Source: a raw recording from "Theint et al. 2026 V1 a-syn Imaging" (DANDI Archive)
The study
The authors inject primary visual cortex (V1) of Thy1-jRGECO1a mice with alpha-synuclein pre-formed fibrils, which seed aggregates like those in Lewy body dementias, or with a control solution, and image the awake mice through a cranial window over the following months.

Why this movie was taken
To record activity during visual stimulation, 2 months after injection; the file does not say which injection this mouse got. Two-photon imaging of upper-layer V1, awake and head-fixed. jRGECO1a, a red calcium indicator, brightens in neurons and their processes when they fire; it does not report aggregates. Left: fluorescence, fixed contrast. Right: same field, dF/F above each pixel's 30th percentile in this clip, 0% black to +85% white; faint flickering grain is photon noise. By protocol, gratings drifting in one of 8 directions were shown to the opposite eye for 1 s, with 3 s gray between; onsets and directions are not in the file. 150 frames, 0 to 59.6 s, each averaging 4 raw frames (10 Hz), so 0.4 s apart; an excerpt of a 1500-frame recording. Pixels 1.1 µm. Rigidly aligned; motion in depth remains; bleaching uncorrected.

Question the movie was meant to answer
Which neurons change in fluorescence while gratings are shown, when, and how strongly?

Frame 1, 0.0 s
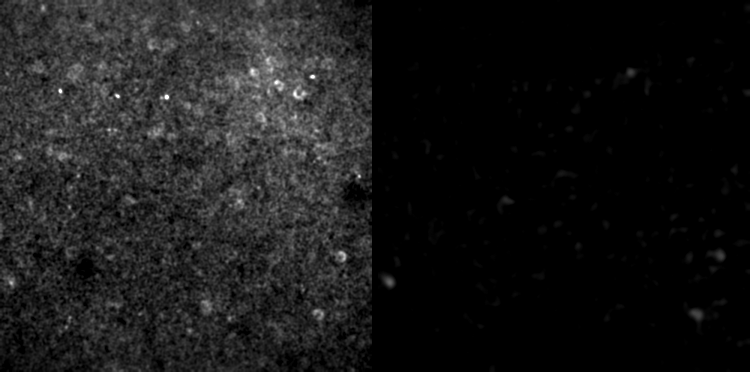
This is a patch of upper-layer visual cortex in an awake mouse, where excitatory neurons (the main cells expressing Thy1-driven jRGECO1a) sit in a dense mesh of dendrites and axons. When a neuron spikes, voltage-gated channels admit calcium, which binds jRGECO1a and brightens it; the signal then outlasts the spikes by hundreds of milliseconds as calcium is cleared. In mouse V1, many neurons prefer particular drift directions, so each grating should recruit a sparse, different subset, shaped also by inhibition and arousal. The study asks whether seeded alpha-synuclein disturbs such activity, but this mouse's injection is unknown.

Several somata appear as rings because the indicator fills cytoplasm and is largely kept out of the nucleus; the diffuse glow between them is neuropil. Round dark gaps are probably blood vessels, and the small, intense puncta, silent in dF/F, may be lysosomal indicator or lipofuscin; they cannot be read as aggregates.

The network is mostly quiet now. Only a few cells sit modestly above their own baselines, chiefly two soma-sized spots near opposite sides of the lower field, with weaker ones elsewhere. They could be finishing or beginning a transient; one frame cannot separate these, nor link them to a grating.

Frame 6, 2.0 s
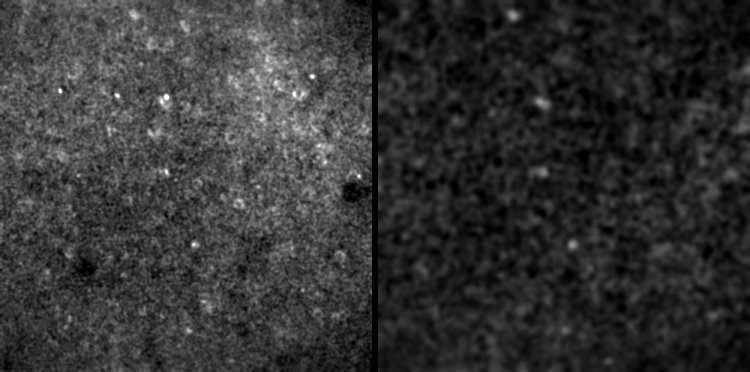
Single neurons are now firing in brief, staggered episodes while the neuropil around them climbs. A neuron in the brighter region above the large dark vessel jumps up within one 0.4 s frame, peaks at 0.4–0.8 s and stays partly raised until 1.6 s. In V1 of Thy1-jRGECO1a mice the signal halves within about 0.11–0.18 s of the last response peak (PMC6181368), so this cell probably kept spiking for about a second. A more central neuron brightens at 0.8 s and has largely decayed by 1.2 s, as after a shorter burst. By 2.0 s different cells are up: one near the top, one beside a steady bright punctum, and two smaller spots farther down that could be small somata, processes or cells partly in focus.

This turnover would fit differently tuned or spontaneously active cells, but no stimulus can be assigned. The lower-field cells lit at 0.0 s faded within a frame or so, so they were probably ending transients. The neuropil steps up after that frame and is highest at 2.0 s. The steady puncta do not rise in proportion, so stronger synaptic or axonal activity is likelier than a change in illumination or focus.

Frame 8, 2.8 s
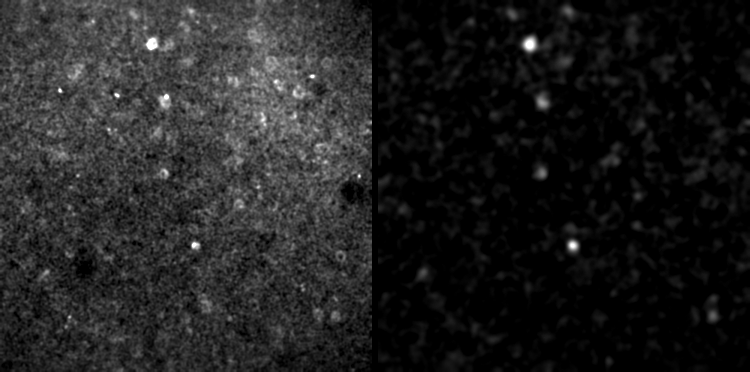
A small group of neurons is now active together, and two of them are building strongly. A soma near the top, at baseline at 2.0 s, rises modestly at 2.4 s and reaches the top of the dF/F scale by 2.8 s, so calcium probably entered through repeated spikes faster than it was cleared. The lowest of the small spots noted earlier also strengthens sharply in the last frame. Between them, the cell beside the steady punctum and the more central one stay raised for 0.8 s, suggesting continued firing. The topmost cell active at 2.0 s is fading.

The neuropil falls meanwhile, from its high at 2.0 s, although these somata are still rising. The steady puncta keep their brightness and the fine structure of the tissue is unchanged, so a shift of the plane is a poor explanation; the diffuse input seems to be subsiding before the active cells do. Shared visual drive could recruit such a sparse group, but so could spontaneous activity.

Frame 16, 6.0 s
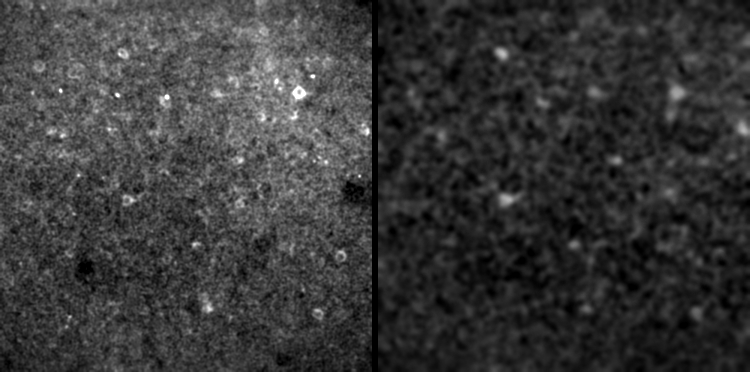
The sparse group fell silent, two familiar neurons fired in turn, and several cells are now rising together. All four somata or spots active at 2.8 s drop sharply by 3.2 s and are at baseline by 3.6–4.0 s, so their firing had stopped and calcium was being cleared. The neuropil sinks with them while the steady puncta hold, so this is probably a real lull rather than a change of focus.

The neuron above the large vessel then brightens at 4.4 s, and the more central soma leaps to the top of the scale at 4.8 s, as after a strong burst. These are the same two cells that fired at 0.4 and 0.8 s, each now returning about 4 s later, the length of the grating cycle. Both are quiet again by 5.6 s.

At 6.0 s several scattered cells rise moderately, including a ring in the brighter region, and the neuropil reaches a new high. This could be synaptic drive from a grating or arousal.

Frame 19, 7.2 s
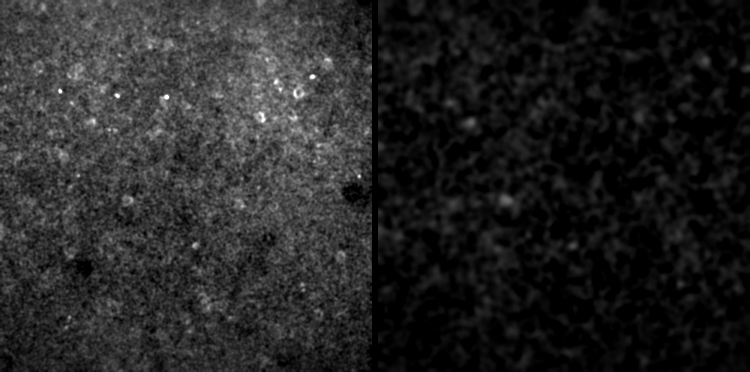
The rise at 6.0 s grows into the broadest co-activation so far, then collapses. By 6.4 s about ten scattered somata and small spots are raised above the brighter neuropil, and two neurons in the middle of the field go much further, probably through repeated spiking. At 6.8 s the neuropil is falling and the ring in the brighter region is fading, yet those two neurons and the cell beside the steady punctum stay up, and a few other spots newly appear. Such cell-specific timing supports real firing.

By 7.2 s nearly all are close to baseline. Two strong signals shrink to about a third or less in 0.4 s, which simple calcium clearance allows: in Thy1-jRGECO1a mice V1 signals halve in roughly 0.11–0.18 s once activity ends (PMC6181368). The cells therefore probably stopped spiking almost together.

This group event follows the 2.0–2.8 s one by about 4 s, matching the protocol's grating cycle and again including the cell beside the punctum. Visual drive is therefore plausible, but two episodes cannot establish it.

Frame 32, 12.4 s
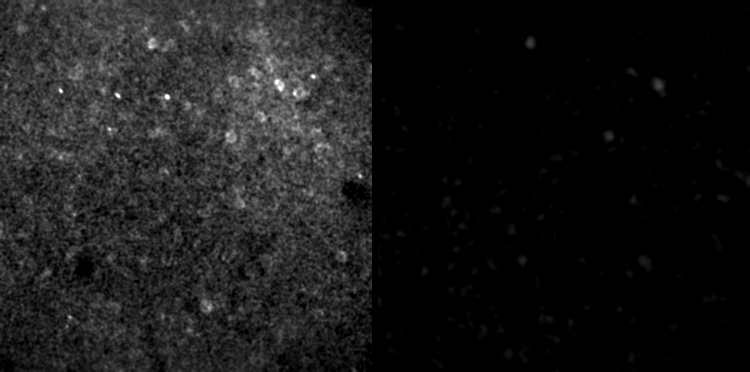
After near silence by 8.0 s, the network fires in two stages: a pair of neurons alone, then a third sparse group event. At 8.8 s the central soma brightens, followed at 9.2 s by the neuron above the large vessel. This pair also fired at 0.4–0.8 s and 4.4–4.8 s, so it returns about every 4 s but between the group events. The neuropil climbs over the same second or two with only modest somatic increases, as it did before the earlier events, which suggests recurring diffuse input.

From 10.0 s several separate neurons are strongly up, led by a soma at the edge of the brighter region and one in the upper corner, with the cell beside the steady punctum and lower-field cells joining while the neuropil falls; such selectivity supports real spiking. A lower central spot fires again at 11.2 s, and at 11.6 s a neuron in the brighter region takes over. By 12.4 s it has weakened and only a few somata stand out modestly.

A third episode roughly 4 s after the last, again including the punctum-side cell, strengthens the case for grating drive, though without onset times it remains an inference.

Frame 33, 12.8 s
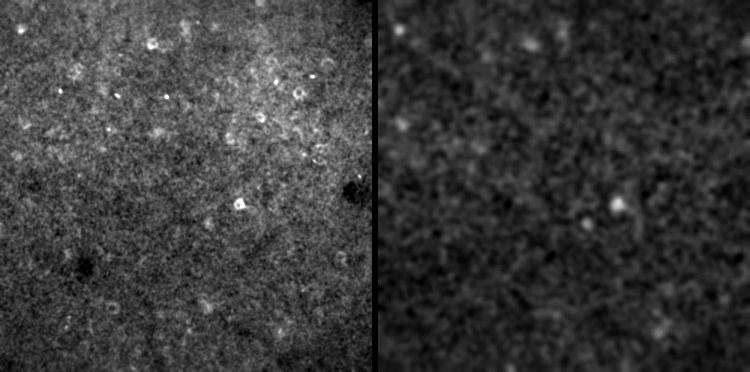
One neuron near the middle of the field fires a burst as the neuropil lifts across the whole plane. Its soma goes from faint to a bright, sharply outlined ring within 0.4 s, close to the top of the dF/F scale. A smaller spot beside it and a few somata toward the upper edges rise less, while the cell near the top stays modestly raised. The two other neurons active at 12.4 s lose their signals, so the active set has changed again.

The neuropil rise is one of the steepest so far. The overall pattern of rings and puncta still matches earlier frames and the puncta do not brighten with it, so widespread synaptic input or arousal is likelier than a large depth movement, though a small focus change could sharpen single rings.

This comes about 2 s after the 10.8 s event, yet it is not random: this central soma also fired at 0.8, 4.8 and 8.8 s, always 4.0 s apart. It appears to follow the stimulus cycle at a different phase from the group events, perhaps responding to the gray interval.

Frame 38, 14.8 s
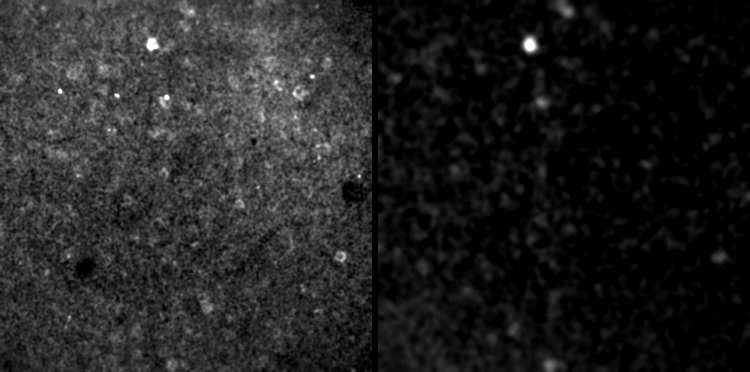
The network passes from the between-event firing of a few cells to a group event dominated by one neuron. At 13.2 s the central soma stays high, its smaller neighbour strengthens, the neuron above the large vessel rises and a lower-field cell joins. By 13.6 s they are near or falling to baseline. Spiking probably stopped, and so quick a loss fits the rapid decay of this indicator in Thy1-jRGECO1a cortex (half-decay about 0.11–0.18 s, PMC6181368).

The soma near the top then rises modestly at 14.0 s, hits the scale limit at 14.4 s and holds it at 14.8 s while the neuropil falls. A signal this strong and confined to one cell, against the background trend, points to repeated spikes. Its filled look probably reflects display clipping rather than nuclear calcium. The same soma led the 2.8 s event but not the two between, as expected of a cell tuned to certain gratings.

The cell beside the steady punctum is modestly up at 14.4–14.8 s, roughly 4 s after its last episode, which fits the suspected grating rhythm. The pair active at 12.8–13.2 s keeps its own 4 s spacing, so it may follow the gray part of the same cycle rather than fire spontaneously.

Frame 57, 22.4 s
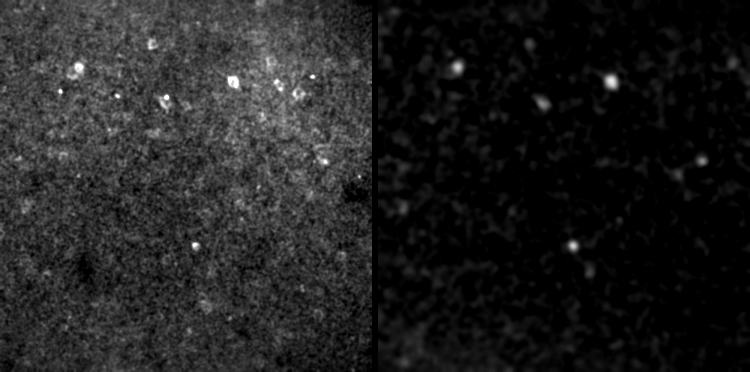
The network alternates between sparse group events and single neurons firing in the gaps. The strongly active soma near the top at 14.8 s is back at baseline by 16.0 s, when almost nothing is raised. At 16.4–16.8 s the neuron above the large vessel fires again in the gap between events, and a soma at the top edge flashes strongly. From 18.0 to 18.8 s a small central spot, a more lateral central neuron and the cell beside the steady punctum form the next group, the first reaching the scale limit. One neuron in the brighter region's margin fires alone at 20.4 s, and the above-vessel neuron again at 21.6 s. At 22.0–22.4 s a largely different set is active: two strong somata in the upper field, a lower central spot, a small spot near the vessel, and again the punctum-side cell.

Activity at 14.8, 18.4 and 22.4 s extends the roughly 4 s rhythm, so grating drive is now the likelier explanation, with changing directions probably recruiting different neurons. The punctum-side cell has joined every group event so far and stays near baseline between them, so it is probably broadly tuned. The above-vessel neuron does the reverse, firing before or between events.

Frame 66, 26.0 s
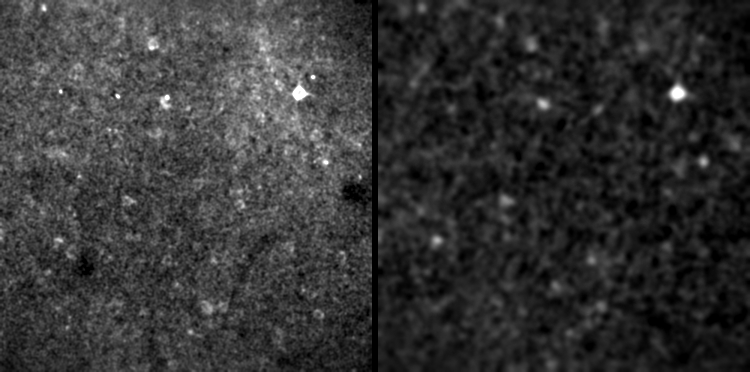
The group falls quiet, a few single neurons fire in the gap, and another sparse group then switches on around a very strong burst. By 23.2 s all the cells active at 22.4 s are near baseline, while an upper-field soma flashes in that one frame. The neuron just above the large vessel brightens at 23.6 s, stays raised at 24.0 s and is quiet by 24.8 s, keeping to its pattern of firing outside the group events.

At 26.0 s a soma in the brighter region jumps from baseline to the scale limit within 0.4 s. Its ring was already visible in most of the quieter frames, so rapid calcium entry from several spikes explains this better than refocusing. The punctum-side cell, a small spot near the vessel and a weak soma near the top return with it, all also raised at 22.4 s.

The 3.6 s gap fits the suspected grating cycle, with a new dominant neuron perhaps preferring this direction. That soma was also raised in the 6.0–6.8 s event, along with another cell active now, so the two stimuli may share an orientation.

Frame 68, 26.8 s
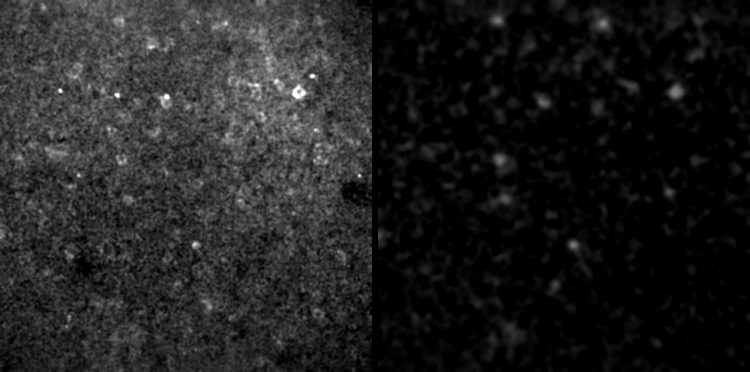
The dominant neuron in the brighter region is firing less after its burst, while the rest of the active set turns over. Its signal steps down from the scale limit through 26.4 s to a moderate level at 26.8 s. jRGECO1a signals in Thy1 mice halve within about 0.11–0.18 s in V1 (PMC6181368), so a decline spread over 0.8 s probably means continued spiking at a falling rate rather than clearance alone. Its dark nucleus reappears as it dims, so the filled look at 26.0 s probably came from display clipping or a slightly different plane. The punctum-side cell stays modestly raised throughout, but the spot near the vessel holds only to 26.4 s and the lower-field spot is lost within one frame.

By 26.8 s two somata near the top edge and a few central cells or spots are up, one with a faint tail that may be a process. They rise against falling neuropil, which favours late or offset firing. However, several rings newly sharpen in the same frame, so movement in depth may account for part of this turnover.

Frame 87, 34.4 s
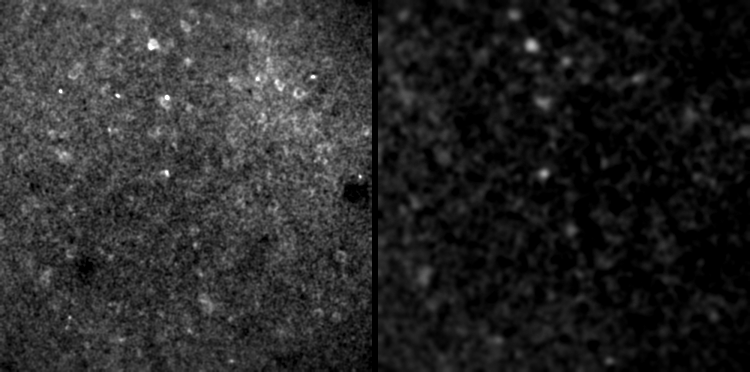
The network falls silent and then produces two more sparse group events, the first dominated by the strongest single-cell response so far. Nearly everything is off at 27.2 s; the lower central spot then fires once more at 28.0 s, and by 29.2 s it too is quiet.

A neuron below the large vessel starts to rise at 29.6 s, saturates the dF/F scale from 30.0 to 30.8 s and is still strong at 31.2 s, so it probably spiked at high rate for well over a second. At 30.4 s a thin process, probably a dendrite, is bright leading from its soma. Its ring was already in view at 29.2 s and the neuropil is low, so spikes invading the dendrite fit better than refocusing. By 32.0 s the ring is only weakly raised, as expected after calcium clearance.

After near silence at 33.2 s, a soma near the top and a small central spot lead the group at 34.0–34.4 s, with the punctum-side cell, which joins both events. This is not a new set: the same cells fired together at 2.4–2.8 s, 32 s earlier, exactly eight 4 s cycles. With eight grating directions, a repeated stimulus order would produce this, which greatly strengthens the case for visual drive.

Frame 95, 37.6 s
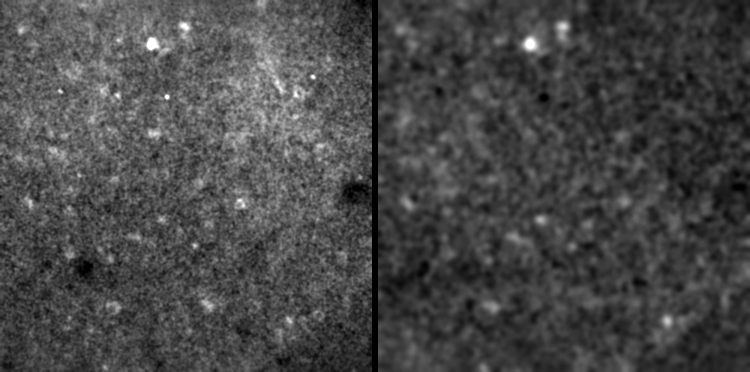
The group active at 34.4 s fires on briefly and falls silent, then one of its members bursts again. The soma near the top, the punctum-side cell and the central spot stay raised at 34.8 s, so they probably kept spiking, but are at or near baseline by 35.6 s. Two lower-field spots and one below centre are then modestly up, followed at 36.0 s by a soma at the edge of the brighter region. By 36.4 s almost nothing is active.

At 37.6 s the soma near the top jumps to the scale limit within 0.4 s, while a neighbour that had begun to rise at 37.2 s strengthens. The neuropil lifts across the field, but the steady puncta dim below baseline. Their signal should not follow spiking, so the plane has probably moved in depth, which could explain much of the diffuse rise and hide the punctum-side cell. The dominant soma far exceeds that shared lift, so repeated spikes remain likely. Coming 3.2 s after 34.4 s, this is a little early for the suspected rhythm.

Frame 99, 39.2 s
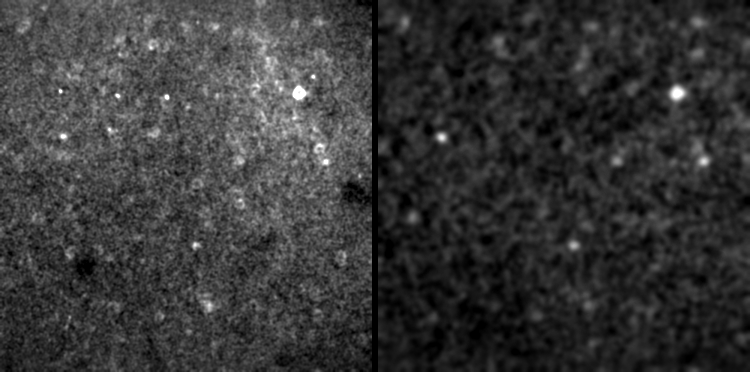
A broad group takes over around one neuron in the brighter region, which probably fires repeatedly. Its soma jumps to the dF/F scale limit by 38.0 s, holds there through 38.8 s and is still strong, though smaller, at 39.2 s, which requires continued calcium entry. A more central cell builds to the limit over 38.0–38.8 s, joined by a spot near the large vessel, the lower central spot and the punctum-side cell. A short, tapering signal directly below the dominant soma at 38.4–38.8 s is probably one of its dendrites, since other short processes also light up around the soma.

The soma near the top loses its saturated signal within 0.4 s as the puncta blur and smear, so real tissue movement probably hastened that fall and may have inflated its 37.6 s peak. By 39.2 s the central cell has largely faded and a separate spot has appeared.

The group peaks about 4 s after 34.4 s, and many of its cells were also active at 6.0–6.8 s, 32 s before: the upper-field soma, the lower central spot, the brighter-region soma and others. Two successive events now repeat after eight cycles, despite the movement, so a fixed sequence of eight gratings is the likely cause.

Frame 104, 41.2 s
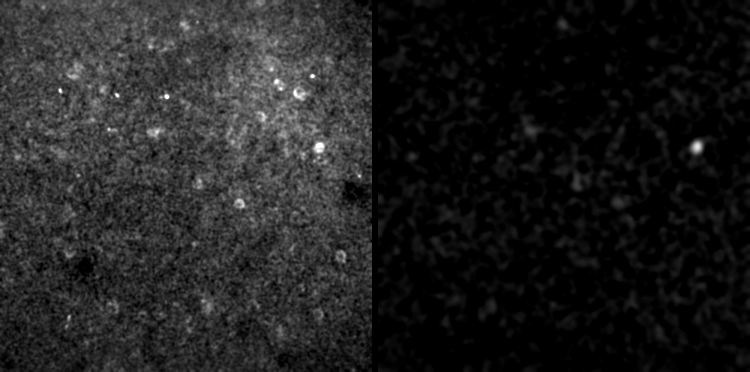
The group winds down, the network goes nearly silent, and one neuron then fires alone. The dominant soma in the brighter region drops by 39.6 s, then fades slowly to baseline by about 41.2 s. Its ring stays visible throughout, so loss of focus is unlikely; the fade is also much slower than the indicator's decay in Thy1-jRGECO1a V1 (half-decay about 0.11–0.18 s, PMC6181368), so the cell probably kept spiking at a dwindling rate.

Activity flares briefly elsewhere at 39.6 s: the lower central spot strengthens and two signals appear on either side of it, one elongated like a process. They could be neighbouring cells or parts of one neuron. All three nearly vanish by 40.0 s, which calcium clearance alone allows, although the plane is still unsettled after the 37.6–38.0 s movement. An active spot on the far side of the field fades over about 1 s.

At 41.2 s the soma just above the large vessel jumps up as the neuropil falls. Its ring was already visible at 40.8 s with little dF/F, so a burst is likely. This is the neuron that has repeatedly fired between group events, so it probably belongs to the gap rather than to the start of the next event.

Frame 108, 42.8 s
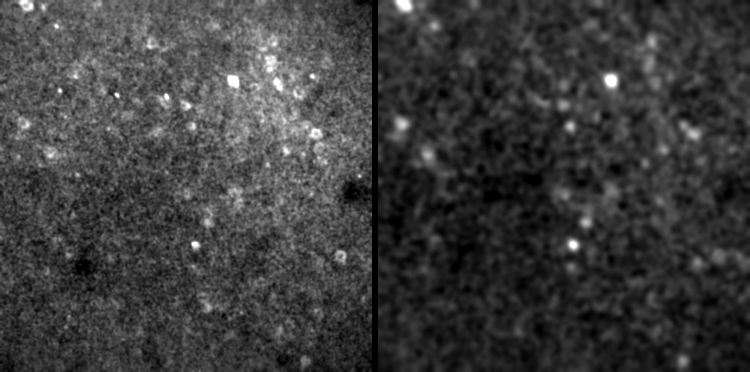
After one more moment of near silence, the network enters another sparse group event that builds over about 0.8 s. The neuron firing above the large vessel at 41.2 s is at baseline by 41.6 s and does not rejoin, so it was not an early member of this group. Its abrupt loss fits simple calcium clearance, because jRGECO1a in these mice halves within about 0.11–0.18 s (PMC6181368).

At 42.0 s a soma at the edge of the brighter region jumps close to the scale limit, then holds that limit at 42.4–42.8 s, as expected from repeated spiking. A soma in the upper corner stays up too and strengthens, while the lower central spot appears at 42.4 s and intensifies. The ring below the large vessel rises only modestly and briefly. By 42.8 s many weaker cells join as the neuropil lifts; the puncta keep their brightness but the fine structure slips slightly, so some of these weak rises may reflect a small focus change.

This set repeats the event at 10.0–10.8 s: the edge soma, the upper-corner soma, a lower-field cell and the punctum-side cell all fired together then. It is the third event in a row to recur after 32 s, as a repeating order of eight directions would give.

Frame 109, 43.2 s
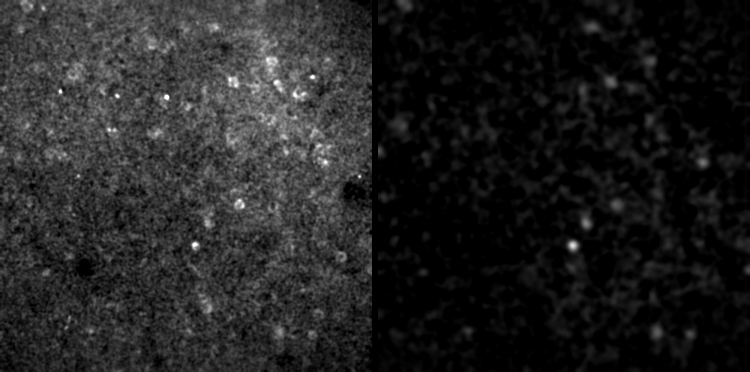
The group event is ending, with one compact source outlasting the rest. The dominant soma at the edge of the brighter region falls from the scale limit to a modest signal within 0.4 s. Its ring stays in view with the dark nucleus showing again, so its spiking probably slowed or stopped and calcium is being cleared. Roughly halving in one frame is no faster than this indicator allows, so no shift of the plane is needed. The upper-corner soma and the whole neuropil subside at the same time, as they have at the end of earlier events, and most weak signals that joined at 42.8 s are gone; that brief spread could have been short-lived firing, helped by a small change of focus.

The lower central spot stays strong against this falling background, and a weaker neighbour just above it also remains, so firing there probably continued or ended later. A more central soma comes into view as a crisp ring but is only slightly raised, so refocusing explains it better than a burst.

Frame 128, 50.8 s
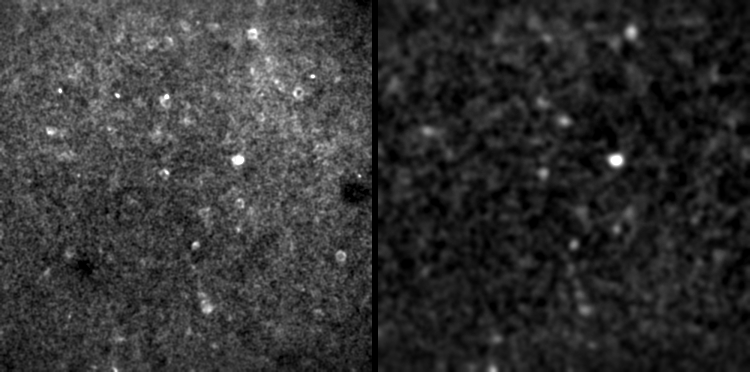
The network passes through two sparse group events, each led by a very strong burst, with near silence between. At 44.0 s nothing is raised, and at 44.4 s a central soma and the ring below the large vessel are only modestly up. At 46.0 s the soma near the top begins to rise, and at 46.4–46.8 s it sits at the scale limit, joined by a cell at the field's edge above the vessel, the ring below the vessel, lower-field cells and the punctum-side cell. These partners and the timing match the 14.4–14.8 s event, 32 s earlier. The near-top soma is the last to fade at 47.2 s, and the field is silent at 48.0 s.

As the neuropil rises again, a few cells fire outside the group: one in the lower field at 48.8 s and two at 49.6 s, toward the top edge and above the vessel. From 50.0 to 50.8 s a central neuron saturates the dF/F scale, with the small central spot, a soma toward the top edge and the punctum-side cell. The first two also led the 18.0–18.8 s event with the punctum-side cell, again 32 s before.

Five consecutive events have now recurred after eight 4 s cycles, so these cells are very probably responding to a repeated order of grating directions.

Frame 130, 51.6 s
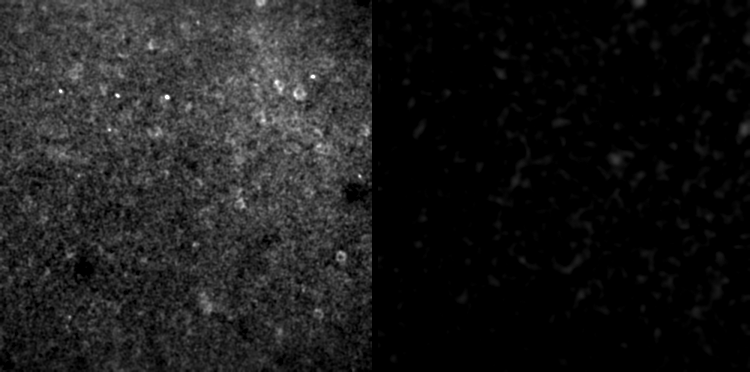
The sparse group event is over within 0.8 s, and the network returns to near silence. The central neuron that led it, at the scale limit from 50.0 to 50.8 s, drops to a moderate signal at 51.2 s and is only faintly raised at 51.6 s. The signal roughly halves with each frame, so its spiking probably stopped or nearly stopped soon after 50.8 s and calcium was cleared, after sustained firing like that of the dominant cell at 38.0–38.8 s. Its weaker partners fade sooner: the soma toward the top edge and the punctum-side cell are almost at baseline by 51.2–51.6 s, when only a few other spots are slightly up.

The neuropil falls across the field in both steps, as it has at the end of other group events. The steady puncta hold their brightness, so this is probably a shared loss of activity rather than a shift in depth. The ring below the large vessel stays visible but unraised at the end, so any brief firing it joined in has stopped.

